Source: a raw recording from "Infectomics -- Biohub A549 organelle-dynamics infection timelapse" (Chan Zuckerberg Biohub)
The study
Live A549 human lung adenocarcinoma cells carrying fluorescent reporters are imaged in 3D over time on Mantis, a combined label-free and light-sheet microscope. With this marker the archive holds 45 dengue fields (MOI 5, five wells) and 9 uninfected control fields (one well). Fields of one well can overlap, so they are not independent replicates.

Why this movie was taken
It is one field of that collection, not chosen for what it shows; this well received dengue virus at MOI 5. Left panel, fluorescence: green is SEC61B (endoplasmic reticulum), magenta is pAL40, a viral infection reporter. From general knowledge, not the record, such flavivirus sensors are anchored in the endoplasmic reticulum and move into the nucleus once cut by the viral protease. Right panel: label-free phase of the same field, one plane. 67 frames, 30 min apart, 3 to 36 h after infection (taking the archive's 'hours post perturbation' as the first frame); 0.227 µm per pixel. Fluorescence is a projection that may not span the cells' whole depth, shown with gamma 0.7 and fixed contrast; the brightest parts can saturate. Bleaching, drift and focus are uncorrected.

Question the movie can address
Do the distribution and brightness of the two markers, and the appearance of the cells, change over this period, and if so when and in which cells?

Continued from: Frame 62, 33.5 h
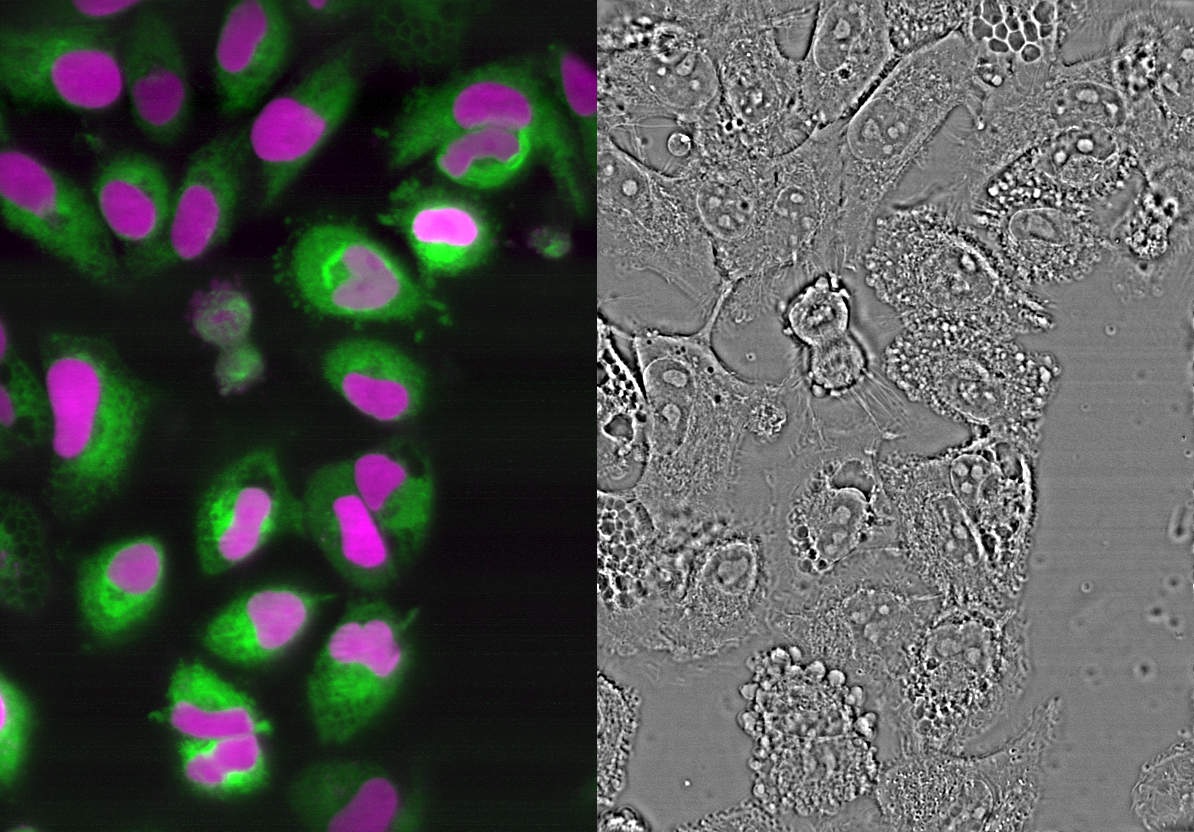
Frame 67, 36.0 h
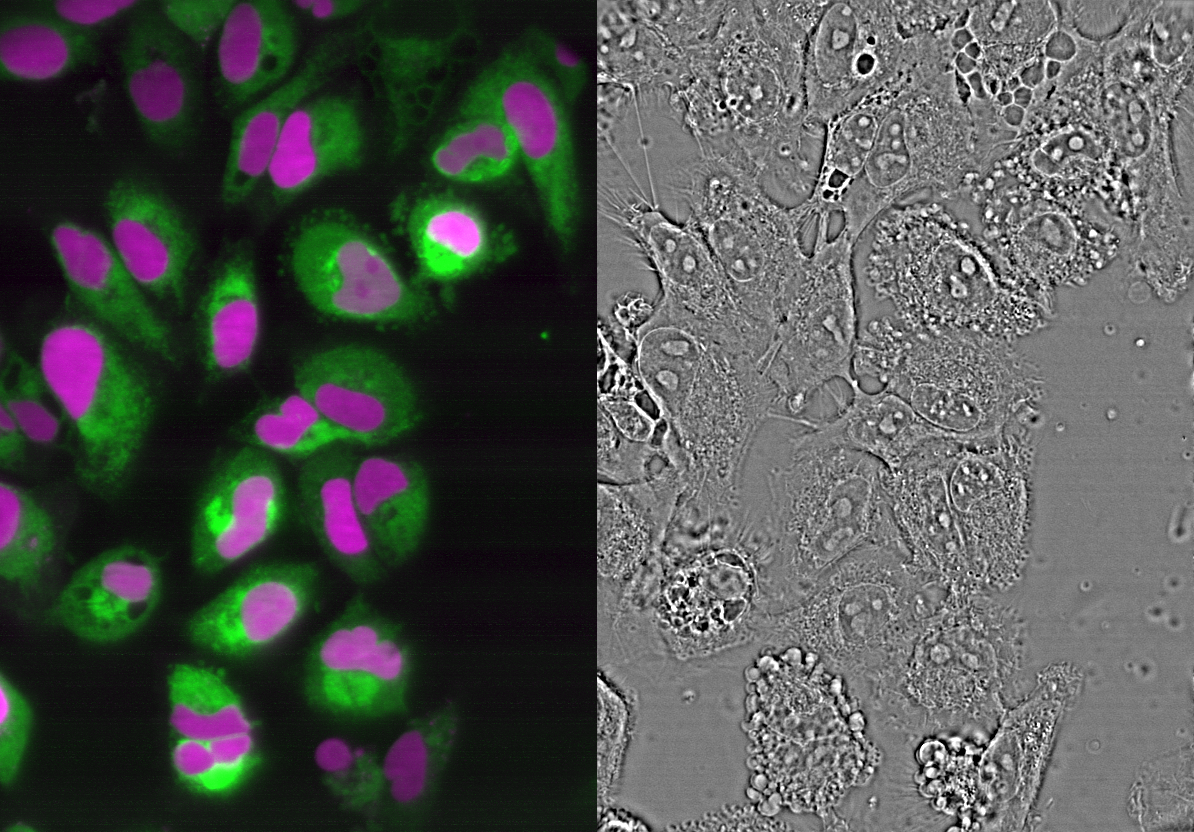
Late in infection, pAL40-positive cells can still divide and re-import sensor. The cell in cytokinesis at 33.5 h gives two surviving daughters. By 34.0 h they are spreading, with pAL40 already concentrated in both nuclei. SEC61B divides these nuclei into compartments, which resolve into one main nucleus in the lower daughter by 34.5 h and in the upper by 35.0 h, probably as lobes unfold.

Death also continues. At the lower edge, one of two adjoining cells with filled nuclei at 35.5 h is a blebbing ball by 36.0 h, its pAL40 in a compact round body, consistent with apoptosis; its neighbour stays attached. The blebbed multilobed pair holds its sensor, though the lower nucleus separates further into rounded compartments.

Vacuolation keeps reversing. The small central cell and the free-edge cell clear their vacuoles by 34.5 h, and a lobed-nucleus cell lower down, strongly vacuolated at 34.5 h, has lost most by 36.0 h. The honeycombed cells at the top and left edges have not, and a cell at lower left vacuolates and contracts from 35.0 h. Uninfected fields at this hour are flat and denser, with dark nuclei and neither honeycombing nor comparable collapse seen. That makes dengue the probable cause of the late injury, though no marker here shows how it acts.

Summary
SEC61B marks the ER, where dengue RNA is translated and the viral protease acts. pAL40 should stay on the ER until cut, then enter the nucleus. At 3 h nuclei are dark and pAL40 is cytoplasmic and punctate. Nuclear signal starts to climb at about 6.5 h in one droplet-rich cell and exceeds its cytoplasm by 8 h. Most cells follow by 13 h and keep rising through 15 h, while two sisters born at about 6 h lag behind. Cytoplasmic pAL40 drops in several cells while SEC61B remains, which fits cleavage rather than only greater synthesis. Uninfected nuclei stay dark to 36 h. Cells go on dividing: nuclear sensor disperses at mitosis and returns, usually within about an hour, as daughters rebuild their nuclei, so it behaves as soluble and import-competent. Both late sisters divide again, about 18 and 21 h after their birth. From 18.5 h some cells gather ER against indented nuclei, but this often loosens. Apoptosis-like death appears at 27.5–28 h and recurs to 36 h. Vacuoles appear from 29 h, and at least four cells largely clear them. Most cells stay attached and pAL40-positive at 36 h.

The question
Largely answered. pAL40 distribution clearly changes: nuclei are dark at 3 h, filled in most cells at 15 h and in nearly all at 20.5–36 h, apart from mitotic cells. Onset is asynchronous, mainly 8–15 h. Sensor-filled nuclei rise from 1% of cell area at 3 h to 19% at 13 h and 28% at 19 h. Two fields from other infected wells rise similarly, while three uninfected fields (one well) stay at or below about 8%, without a lasting rise, so the import depends on infection. Saturation, bleaching and projection prevent firm quantification of brightness. SEC61B shows no uniform change; median signal falls slightly, as in uninfected fields. Compact perinuclear patches become more numerous by 17–19 h here but not in the uninfected fields. Cell appearance changes late, with blebbing, nuclear lobing and vacuoles. Cell-covered area hardly grows (36% to 39%), while uninfected fields go from 29–37% to 51%. The uninfected fields show no honeycomb vacuolation or comparable collapse, so dengue probably causes the late injury. With one control well and no marker of mechanism, this remains an association.

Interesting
1. Two sisters share a delayed nuclear pAL40 rise, dark at 13 h and weak at 15 h, then divide again about 3 h apart. They may have inherited low virus dose or low sensor expression from their mother. The lag is clear, the cause is not, and this is one pair. Tracking sister and unrelated pairs, normalised to total pAL40 and followed by viral RNA staining, would separate the two.

2. Dense ER sits in the hollows of indented or lobed nuclei, sometimes soon after division, and the lobed lower pair later blebs. A similar sensor study found perinuclear ER signal rising with nuclear reporter in infected cells only [PMC9640912]. Bright uninfected cells can also pack ER beside the nucleus, so the excess over uninfected fields is suggestive, and a viral cause in any one cell is unproven. Staining for double-stranded RNA and NS3, a lamin marker and electron microscopy, with uninfected high expressors, would test it.

3. Vacuolation from 29 h reverses in at least four cells, so it need not precede death. It may be swollen endolysosomes or dilated ER. Reversal is well supported and the uninfected fields lack it, but its identity is unknown. Markers for LAMP1, the ER lumen and fluid uptake, with a light-dose control, would resolve it.

